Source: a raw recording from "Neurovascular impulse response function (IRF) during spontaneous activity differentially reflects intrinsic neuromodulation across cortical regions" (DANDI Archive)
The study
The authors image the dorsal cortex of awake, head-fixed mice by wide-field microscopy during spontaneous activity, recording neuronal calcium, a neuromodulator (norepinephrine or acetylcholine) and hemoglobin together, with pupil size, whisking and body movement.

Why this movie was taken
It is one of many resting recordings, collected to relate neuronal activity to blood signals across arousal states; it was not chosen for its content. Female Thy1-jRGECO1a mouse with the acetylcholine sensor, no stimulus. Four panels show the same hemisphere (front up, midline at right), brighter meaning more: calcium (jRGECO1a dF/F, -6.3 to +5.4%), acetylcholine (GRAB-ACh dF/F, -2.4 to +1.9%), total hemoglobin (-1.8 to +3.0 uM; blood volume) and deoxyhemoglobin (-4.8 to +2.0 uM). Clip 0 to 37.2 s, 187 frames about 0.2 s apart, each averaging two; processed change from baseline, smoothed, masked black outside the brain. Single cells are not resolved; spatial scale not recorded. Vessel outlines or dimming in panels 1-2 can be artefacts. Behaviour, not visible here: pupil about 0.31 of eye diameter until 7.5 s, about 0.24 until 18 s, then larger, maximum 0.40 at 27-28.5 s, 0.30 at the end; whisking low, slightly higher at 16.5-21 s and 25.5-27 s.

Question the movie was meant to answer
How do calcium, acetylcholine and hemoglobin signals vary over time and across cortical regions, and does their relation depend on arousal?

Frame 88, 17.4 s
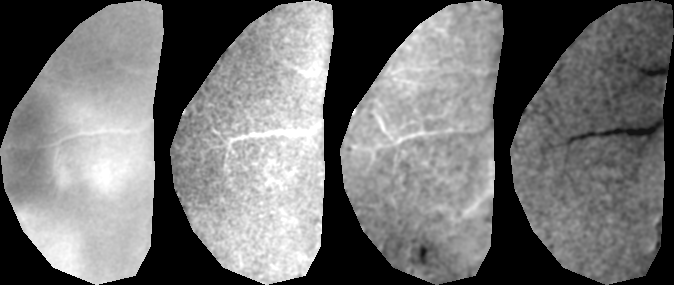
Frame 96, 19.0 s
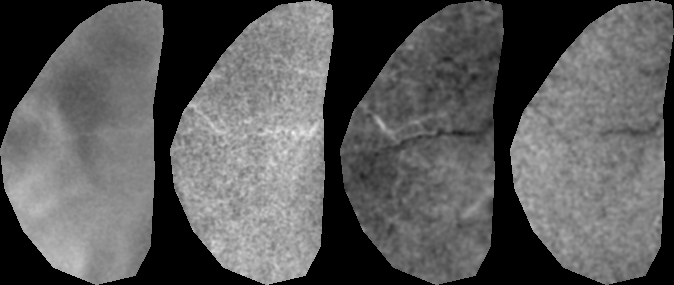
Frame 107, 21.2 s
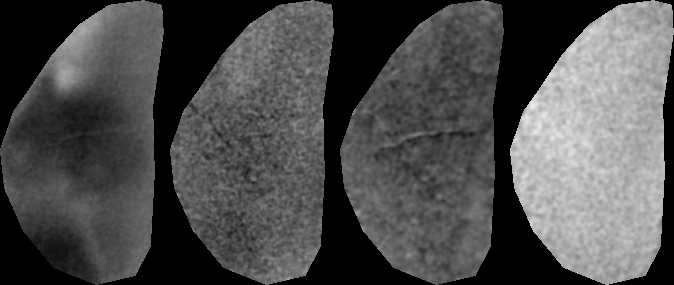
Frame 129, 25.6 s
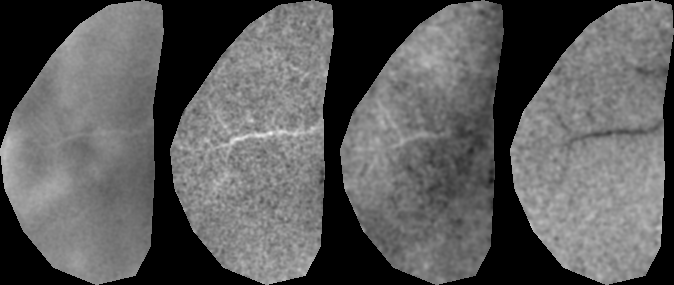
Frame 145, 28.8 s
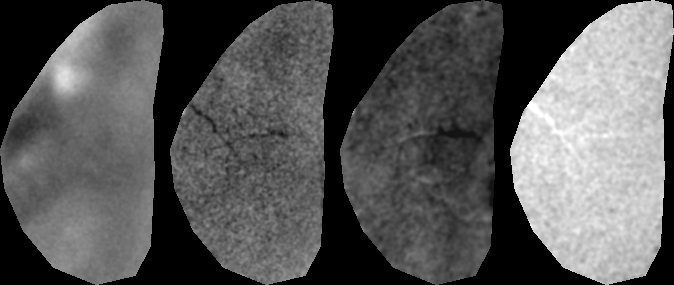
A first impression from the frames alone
Both steady, high-acetylcholine active states are followed by loss of blood volume. Twice, neurons change from burst-and-pause cycling to even, widespread activity with a high acetylcholine signal (17.4-18.8 s and 26.2-27.4 s). Both times total hemoglobin then falls almost everywhere, with lows near 19.4 s and 28.2 s. Ordinary neurovascular coupling predicts a rise, and acetylcholine is usually described as a dilator. Inference: noradrenergic constriction may outweigh local dilation, synchronized bursts may drive vessels better than the same mean activity spread evenly, or blood pressure may change. A third fall at 31.4-32.2 s has no such state before it, and the hemisphere oscillates anyway, so two matches could be chance.

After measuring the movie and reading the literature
Two steady brain states followed by blood-volume falls
In one 37-second recording of one mouse, blood volume failed to rise during two of two steady, widespread active states and was low after both, whereas it rose during all nine comparable states in five other clips; similar falls also occur elsewhere in the same recording, so chance timing is not excluded.

The description holds for two of two events in one clip of one mouse. Two windows (17.4-18.8 and 26.2-27.4 s) have the steadiest cortex-wide calcium of the recording, and a detector that ignores hemoglobin finds them at all nine threshold settings. The acetylcholine signal rises in both, though hemoglobin could account for part of its size. Total hemoglobin falls in 96 and 100% of pixels, by 1.7 and 1.1 uM, with lows at 19.4 and 28.2 s.

The cause is untested: noradrenaline, blood pressure, sleep state and raw motion are unavailable. 

Two things are joined in the title. A fall as activity wanes is general: 8 of 8 windows with waning calcium in the other clips, one barely; undershoots after stimulation are known. The missing rise is not: in 9 of 9 windows with rising calcium in five other clips, including this mouse in another run, volume rose; here it changed by -0.92 and -0.02 uM. So steadiness itself does not lower volume, and the idea that bursts drive vessels better gains no support.

A response function learned from the other clips predicts them when held out (r 0.51-0.68) but not this one (r -0.07). Volume after the two states lies 0.86 uM below prediction, lower than in any of 157 shifts, while during them the shortfall is ordinary (-0.17, p 0.60). Oxyhemoglobin rose clearly in the second state and, depending on thresholds, in the first, so lost volume need not mean lost flow.

In this clip volume is high only while the pupil is smallest (+0.79 uM, against -0.09 before and -0.26 after). This resembles the constriction on waking in head-fixed mice, the nearest paper opened, and the dataset's abstract, where coupling fails at high arousal and noradrenergic constriction is invoked. But the pupil relation has p 0.08 here and is absent or opposite in the other four clips with pupil data. I therefore put arousal-linked constriction at 45% and noradrenaline specifically at 30%.

Chance phase is nearly as likely. The clip has seven falls, six shortly after a deoxyhemoglobin dip; three without such a state equal or exceed the second. The drop from before to after has p 0.01-0.02, the drop from during to after 0.10-0.12, for windows chosen by eye.

What is left as new is the instance alone. Averaging and smoothing could not create it; excerpt selection could make coincidence look like a rule. It should be tested across all runs, with norepinephrine-sensor mice and raw images.

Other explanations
1. Chance phase of ongoing vasomotion (~40% as the whole explanation, likely contributing). For: 7 falls in the clip, 6 of them 0.6-1.4 s after an HbR dip, and 3 without such a state (7.2, 11.8, 32.2 s) at least equal the second; calcium predicts HbT poorly throughout the clip (r -0.07), not only around the states; post minus during is not significant for the two windows (0.10 circular shift, 0.12 phase-randomised). Against: post minus pre p 0.02 and 0.01, windows post hoc. 
2. Ordinary fall at the end of activity (~80% for the post-state part; low for the missing rise). For: 8 of 8 elsewhere. Against: the first fall lies mainly inside the state, and the transferred response function does not predict the low values. 
3. Steady activity drives vessels worse than bursts (~10%). Against: 9 of 9 steady windows with rising calcium elsewhere had higher HbT, at all thresholds none fell. 
4. Deoxyhemoglobin washout, venous emptying or hemoglobin unmixing error (~20% for part of the first fall). For: HbR falls as HbT falls. Against: afterwards HbO has fallen too. 
5. Blood pressure, respiration, posture (~10-15%): not recorded. 
6. Motion (~5%): interior affected, weak motion test negative. 
7. ACh contamination by hemoglobin: possible. HbR and HbT explain 58% of tissue ACh variance, leaving +0.60% of +1.55 and +1.27%; this cannot separate contamination from true covariation.

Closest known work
Nearest paper opened: PMC7758068, Turner 2020 (passages): head-fixed mice have raised HbT and large low-frequency oscillations in NREM sleep, and arterioles constrict rapidly on waking. Same: volume falls with rousing. Differs: scored sleep states; here only pupil size, no EEG/EMG. 
Dandiset abstract (read; no PMC id): same preparation and lab; coupling fails at high arousal, NE vasoconstriction; differs in resting on NE measurement and statistics, not two episodes in an ACh-sensor mouse. 
PMC4922613, Pisauro 2016 (passages): a global hemodynamic component in awake mouse visual cortex correlates with pupil size, noradrenaline suggested; no calcium or ACh; I did not establish its sign. 
PMC8802326 (passages): review; low arousal goes with higher blood volume. 
PMC12604857 (passages): blood-volume undershoot after whisker stimulation; like the post-state fall but evoked. 
PMC11177117 (passages): similar microscope with jRGECO1a, GRAB-ACh and Hb; no such claim in passages read. 
PMC10352318 (abstract only): arousal transitions occlude evoked coupling with large volume decreases, in neonatal mice. 
Left as new: only this instance, two spontaneous events with calcium, ACh and hemoglobin recorded together.

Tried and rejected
Pupil size as a general predictor of lower HbT: negative in 1 of 5 clips with pupil data (-0.72, p 0.08), near zero or positive in 4; after removing mean calcium the values are -0.72, -0.25, -0.34, +0.62, -0.07. Not a general rule here. 
Parcel-wise calcium-HbT lag correlation: weak early in this clip (0.22 at 1.2 s), 0.06 at 0.8 s late, with a non-causal maximum of 0.39 at -1.0 s; 0.47-0.75 in four other clips. Poor coupling spans the clip. 
Large calcium onsets: HbT at 1.4-2.6 s is -1.49 and -0.93 uM for the two states; 1 of 20 elsewhere is comparable (-1.09, same mouse, other run). Two other large onsets in this clip (11.2, 31.8 s) come in falling HbT and recover to +0.03 and +0.57. 
Edge or motion as cause: not supported. 
Steady pattern itself lowers volume: rejected (0 of 9 elsewhere). 
Projection and processing: the movies are 2-frame averages of processed change-from-baseline data, smoothed 1-1.5 px and clipped. Averaging to 0.2 s and slight smoothing cannot create a fall lasting over a second across the hemisphere; clipping shrinks it. The choice of a 37 s excerpt from a high-pupil-variability half of the run, and of two windows by eye, could make a chance match look meaningful. Baseline or unmixing errors cannot be tested.

